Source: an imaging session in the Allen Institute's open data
# A motor cortex neuron that earned water faster by idling higher

For 23 minutes, one neuron in the motor cortex of a mouse controlled the approach of a water spout. Less than four minutes in, the spout began a run of trials in which it arrived twice as fast. The obvious explanation would be that the neuron had learned to burst harder at the right moment. It did burst, but it had done so from the early trials, and mostly when the spout was already within reach of the tongue. What changed was its activity the rest of the time, including between trials, when activity earned nothing. None of the 17 other recorded neurons showed a comparable rise over those trials.

Three things complicate this success. The task was so lenient that imaging noise carried most of the early trials. The neuron began the task quieter than it had been at rest, so about half of its rise was recovery. And in the last five minutes performance collapsed, as the neuron quietened and the image faded beneath a fixed threshold.

## The circuit and the task

The cells lay 125 µm deep in primary motor cortex, in upper layer 2/3, of a five-month-old female mouse. The mouse carried the red calcium indicator jRGECO1a, which brightens when a neuron fires. In these Thy1 transgenic lines it is found mainly in excitatory pyramidal neurons (Dana et al., 2018, PLoS One). The records also list an unnamed injection and a laser wavelength usual for green indicators, so the sensor imaged is not certain. Eighteen hand-picked neurons were followed at 19 images per second. Eight dim patches served as a measure of background, presumably the mesh of axons and dendrites whose light leaks into every cell's signal.

One cell, the conditioned neuron, drove a motorised lick port. Each trial began with a sound cue and the port withdrawn. Fluorescence above a threshold moved the port forward in steps of about 0.7 mm, faster when the cell was brighter. If the port made nine steps within ten seconds, a lick released water. The next trial then waited until the neuron had quietened. The threshold sat at the cell's median resting brightness and never changed.

The mouse earned water on 100 of 130 trials. Its training history is not recorded, but it licked ahead of the port's arrival from the first trial, so it probably knew the apparatus.

Replaying the neuron's signal through the port's control rule reproduces the outcome of 126 of the 130 trials, with a typical timing error of 0.2 s. Such replays can therefore show what other activity would have earned, though not how the mouse would have reacted. Below, a cell's "floor" is its brightness in its quietest moments, and "waiting" is the part of a trial when the port is still out of reach.

## What the conditioned neuron did

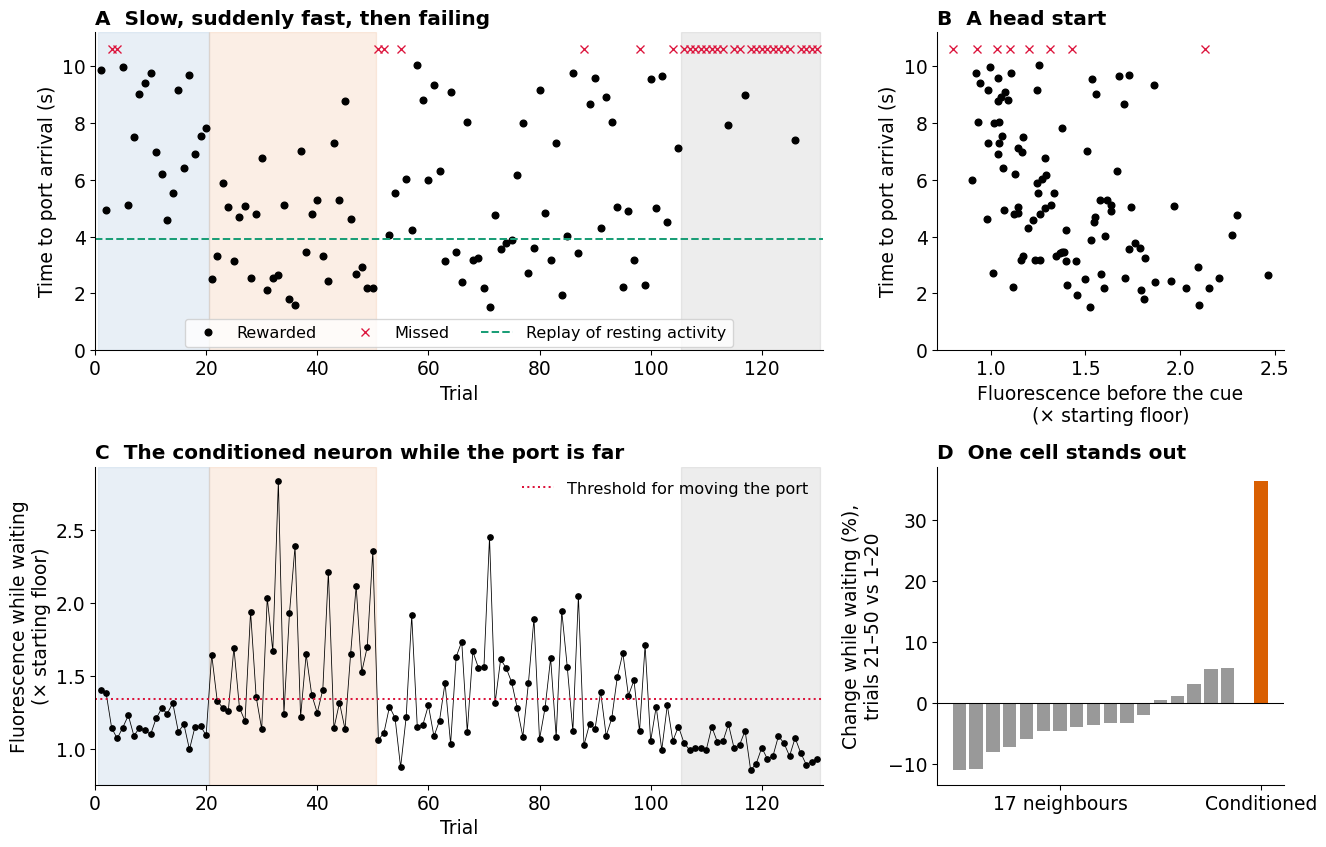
### 1. One cell raised its activity, and the port arrived twice as fast

In the first 20 trials the port took a median of 7.5 s to arrive, and two trials failed. In trials 21–50 it took 3.4 s and none failed (panel A). The change came abruptly, at trial 21. Trials 51–105 were more mixed, with 49 of 55 rewarded and a median of 4.8 s. These blocks were drawn after seeing the data, and the second is the best stretch of the session.

Between the first two blocks, the conditioned neuron's fluorescence during waiting rose by 36% (panels C and D). Its 17 neighbours changed by between −11% and +6%, and the background fell by 5%. The cell's waiting level averaged above threshold on 2 of the first 20 trials and on 18 of the next 30.

A general rise in arousal should have lifted the neighbours and the background too. The brain's position during waiting differed by only about 1 µm between the blocks, and allowing for brief shifts and background fluctuations leaves at least four-fifths of the rise. The neuron's median correlation with its neighbours during waiting was only 0.09, much like theirs with each other.

The extra activity probably came through inputs that few nearby cells share, or from a change in the cell's own excitability. The selectivity agrees with a larger study of the same task, in which changes were sparse and favoured the conditioned neuron (Daie et al., 2026, bioRxiv preprint). With only 17 neighbours sampled, a small group of partners could easily have been missed.

### 2. The gain came from sustained activity that ignored the trial structure

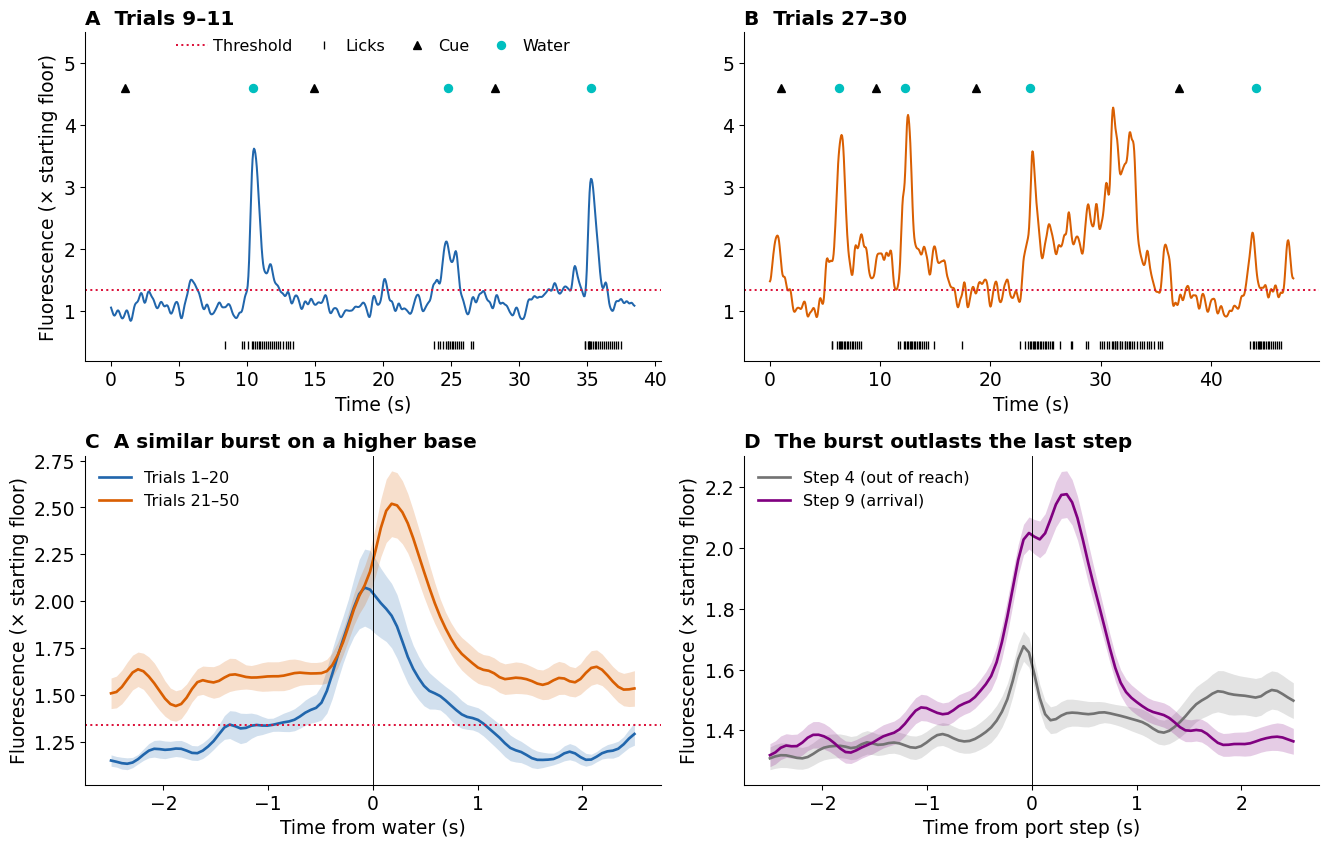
The neuron carried two signals: a burst lasting about a second around the port's arrival, and an uneven, sustained activity beneath it. The burst stood 70% of the starting floor above the waiting level in the first 20 trials, and 64% in the next 30 (panel C). Bursts varied too much to exclude a moderate change, but they did not detectably grow. The base under them rose.

The time was saved accordingly. The first seven steps of the port took 6.5 s early on and 2.5 s afterwards. The last two shortened only from 1.1 s to 0.7 s.

The cue did not switch this activity on. The neuron had no detectable cue response, and in the second before the cue it was already 30% brighter than it had been in the early trials. That level predicted the coming trial (panel B of the first figure). Over the first 105 trials, the port took a median of 7.6 s when the cell started in its quietest third, and 4.0 s when it started in its most active third. The rank correlation was −0.50. It remained −0.38 after allowing for slow drift, brain motion, background and the previous trial's outcome.

Sustained activity also had a cost. On 12 trials, all between trials 28 and 96, the neuron stayed active after the reward and delayed the next trial by more than two seconds, once by almost twelve. In the longest delays the mouse went on licking at the port (panel B here shows one).

Daie and colleagues saw such delays too, but their conditioned neurons typically gained activity in the last second before reward and just after it, with little change before or early in the trial. A plausible mechanism here is that the mouse slipped into a state, perhaps a posture or a small mouth movement, that excited this cell for seconds at a time. With the threshold so near the cell's usual level, a modest steady input would be enough. No video was taken, so this remains a guess.

### 3. Noise carried the early trials, and half of the rise was recovery

The port responded to single images, in which noise made the cell's brightness flicker by about a quarter of its floor. The signal therefore often crossed the threshold while its average lay below. A perfectly steady signal at the cell's early waiting level, with this noise added, brings the port home about 96% of the time, in a median of 7.7 s. That matches the first 20 real trials. With the flicker averaged over a quarter of a second, replay succeeds on only 6 of those 20 trials, but on 26 of the next 30. Early success is thus no evidence of control, whereas the later gain rested on a real rise in the cell's signal.

Replayed, the neuron's activity during 76 seconds of rest before the task brings the port home from 98% of starting points, in a median of 3.9 s. This is largely built in, because the threshold was set from that same rest. Given thresholds by the same rule, every neighbour and even every background patch succeeds from all starting points, about as fast or faster.

The slow start arose because, when the task began, the neuron's mean fluorescence fell to 15% below its resting value. This was the largest drop among the 18 cells; the median neighbour fell by 1%. In trials 21–50 it rose to 16% above rest. About half of the rise thus only restored what the cell had been doing before.

Attending to the task may at first have suppressed this neuron, with reward then favouring a return to a state the circuit already had. That would suit the abrupt change, and it needs no new synapses. Alternatively, the cell may have been chosen during an unusually active minute and simply drifted between quiet and active spells. One session without a control for reward cannot separate these. It shows a selective and useful change, but does not prove that reward caused it.

### 4. The burst came mostly after the port was within reach

The tongue usually first touched the port after the seventh of the nine steps. On 94 of 100 rewarded trials licking began before the port had arrived, and the median lead was 0.7 s. The neuron's burst built up over those last steps. On average it peaked about 0.3 s after the final step and 0.2 s after the water, when it could no longer help. In the first 20 trials, though, it peaked with the water.

Some activity before arrival is guaranteed, since activity is what moves the port. But the burst outlasted this built-in effect (panel D above). In the half-second following the final step, the cell was brighter than it had been a second or two earlier by 70% of its starting floor. After the fourth step the figure was 10%. After the imaginary arrivals in replayed resting activity it was 27%.

The brain shifted by about 1.7 µm during licking, which probably explains little of this. Two jumps of 6–7 µm in the tracked position, in roughly the opposite direction, dimmed the cell by 19% and 35%. In proportion, the licking shift would brighten it by about a tenth at most.

The likely source is input related to reaching for the port, touching it or expecting water. If so, the task closes a positive feedback loop: a near port excites the neuron, and the neuron pulls the port nearer. Sustained activity would cover the long first part of the journey, and the loop would finish it.

## What the surrounding circuit did

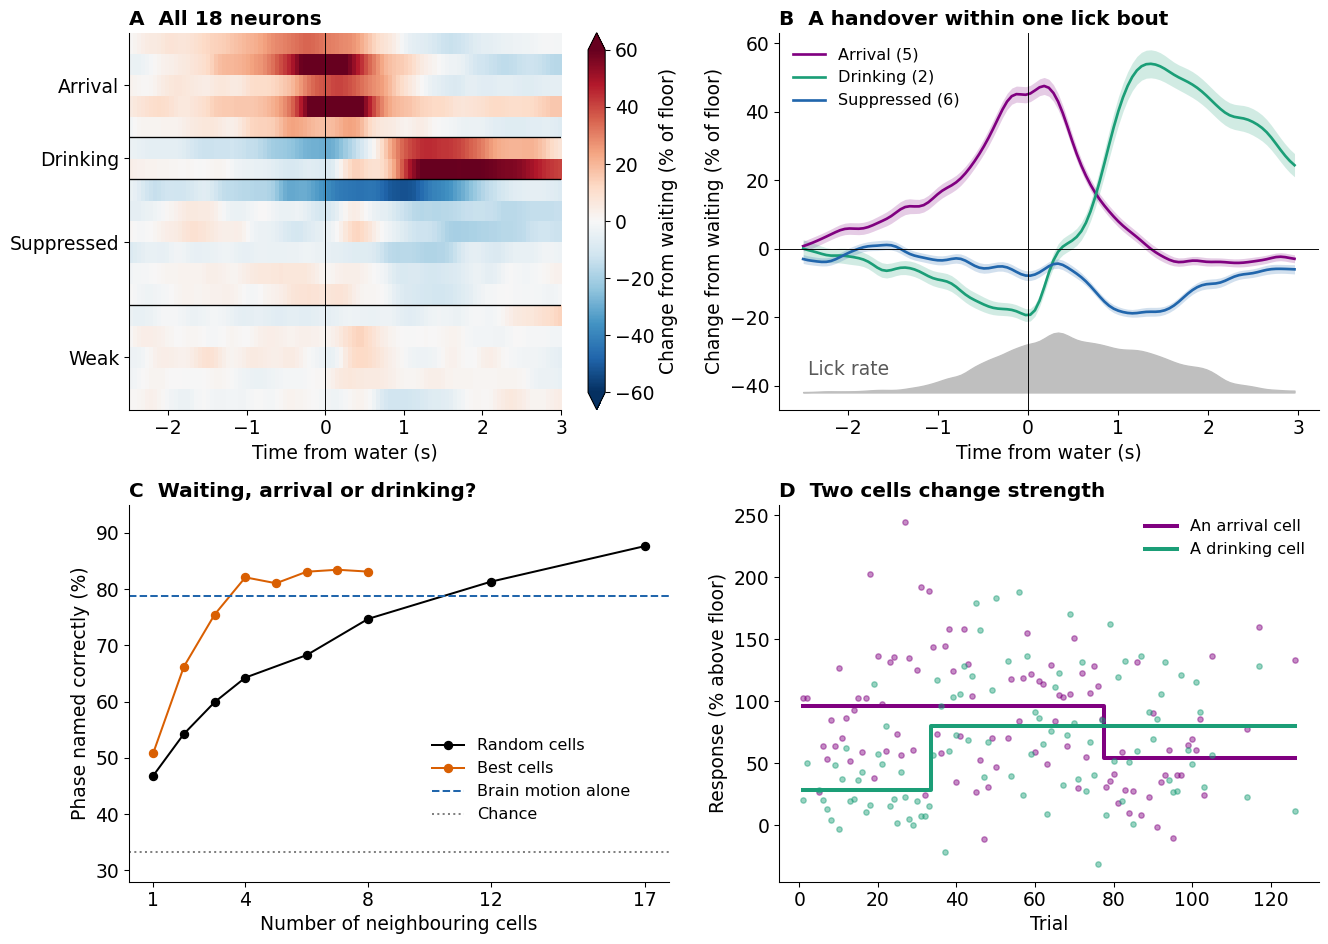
### 5. Activity passed from one group to another within a bout of licking

Compared with waiting, five of the 18 neurons, including the conditioned one, were excited around the port's arrival. They rose by 25–65% of their floors and peaked within half a second of the water (panels A and B). The background itself brightened by 16% at this moment. Without allowing for it, ten cells would have seemed excited.

Two other neurons took over during drinking. They reached their height about 1.3 s after the water and averaged 37% and 54% above their waiting levels, again in units of floor. One of them was first suppressed, by 24%, while the arrival cells were active.

Suppression was the commonest response to drinking. Seven neurons, one of them an arrival cell, fell by 7–29% between 1 and 2.5 s after the water, while the background was back at its waiting level. The most strongly suppressed cell was active during waiting and fell away as the port came near.

Lick rate alone cannot explain the handover. The mouse licked 6.7 times a second both when the water came and one second later, yet the two groups had swapped places. The cells seem to distinguish obtaining water from consuming it, perhaps because reaching and swallowing use the tongue and jaw differently. Local inhibitory neurons could produce the suppression, as could a withdrawal of excitation. Neither was measured.

Brain motion accompanies licking, so the two are hard to separate. Discarding everything that varies with simultaneous motion, a harsh test that also removes real signal, leaves three of the five arrival cells, both drinking cells and two or three of the seven suppressed cells. The most strongly suppressed cell is not among them, so suppression is the least secure of the three responses.

### 6. Four cells tell the phase of a trial, and their timing is stable

Half a second of activity was enough to tell waiting, arrival and drinking apart on held-out trials, where chance is 33% (panel C). One random neighbour gave 47% correct, four gave 64%, eight gave 75% and all 17 gave 88%. Four well-chosen cells gave 82%, and they were always the same two arrival cells and two drinking cells. The conditioned neuron alone gave 49%, so controlling the port did not make it a specially good reporter of the trial.

These phases also differ in plain bodily ways. Brain motion alone gave 79% and the background patches 61%. With signal related to simultaneous motion removed, the 17 cells still gave 73%, but only 52% once motion up to a second earlier or later was removed too. The readout probably reflects what the mouth is doing more than any abstract knowledge of the task.

The cells kept their places in the sequence. For the seven arrival and drinking cells, the response time course in the first 50 rewards correlated with that in the last 50 at 0.92–0.97. The median over all 18 cells was 0.79, close to the 0.84 between alternate trials. A readout built on the first half of the session scored 87% on the second.

Strength was less fixed in two of the seven (panel D). One drinking cell's early response rose from 29% to 80% above its floor at about trial 34 and stayed high; over the usual drinking period the rise was from 40% to 72%. The mouse made 12 licks in the two seconds after water both before and after this change. One arrival cell waxed and waned, falling from 96% to 54% at about trial 78 and recovering on the last few rewards. Both shifts exceeded those in shuffled trial orders. Stable inputs probably set when each cell fires, while its gain can shift within minutes. Large changes were thus not confined to the cell that controlled reward.

## Why it ended

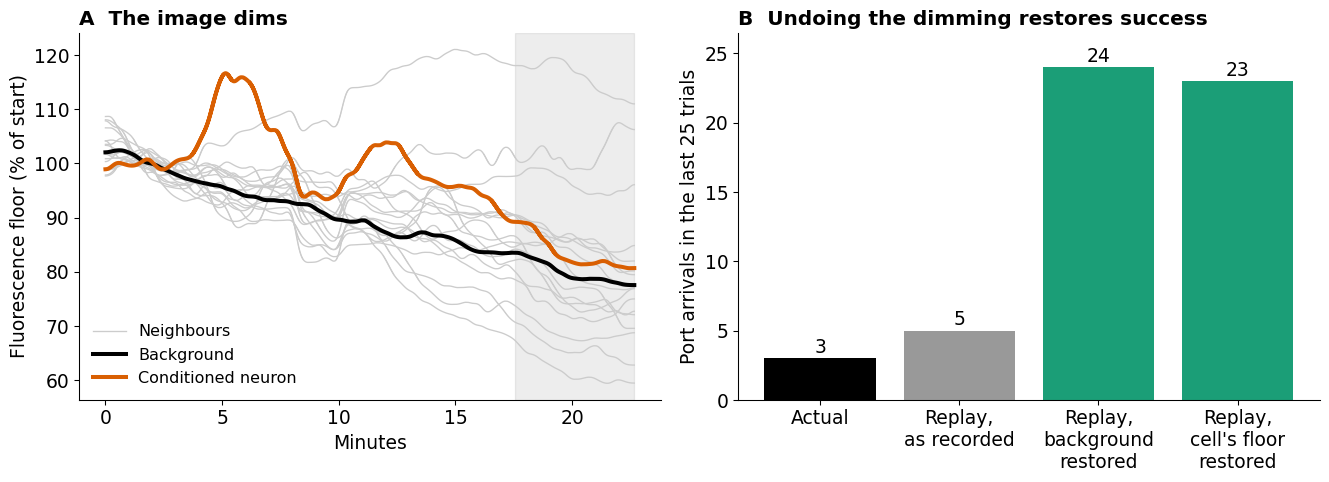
### 7. A fading image and a quieter neuron together broke the loop

After succeeding on 97 of 105 trials, the mouse succeeded on only 3 of the last 25. This looks like a mouse that has drunk enough, but the task had also become harder. Relative to the first 20 trials, the background floor had dimmed by 21%, the median neighbour's by 20% and the conditioned neuron's by 17% (panel A). Bleaching and a slow drift of focus probably both contributed, since the image slid by almost 4 µm and one cell brightened by 15%.

The threshold did not follow. The neuron had spent 64% of its time above it in the best block, and now spent 13%. Replayed as recorded, the last 25 trials yield five arrivals. With the dimming undone, the same activity yields 23 or 24, in about six to seven seconds each (panel B). Even 10% more brightness yields 14. Like the early successes, these depend on noise: with the flicker averaged out, undoing the dimming yields only six.

Dimming alone was not enough, for the activity of trials 86–105, replayed at the final brightness, still succeeds on 16 of 20. The animal had changed as well. Measured against the fading background, the neuron's waiting level was 45% above its starting value in trials 21–50, 33% above in trials 51–105, and only 7% above at the end. The mouse also stopped reaching early. When the port got to its seventh step, the mouse had licked ahead of arrival or time-out on 96 of 100 earlier trials, but did so on just 2 of 10 late ones. It still took all three late rewards within about a third of a second, and licked for them as much as before.

The neuron had returned to roughly the level of activity that earned water on 18 of the first 20 trials, and that level was no longer enough. Dimming was gradual and the collapse sudden, so one guess is a vicious circle. Slower approaches brought fewer rewards, the mouse stopped reaching, and the loss of the reaching-related burst removed the last push. Waning thirst could equally have started the slide. In either case, the sustained activity had probably been hiding the fading signal for many minutes, and the loss showed only when that activity stopped.

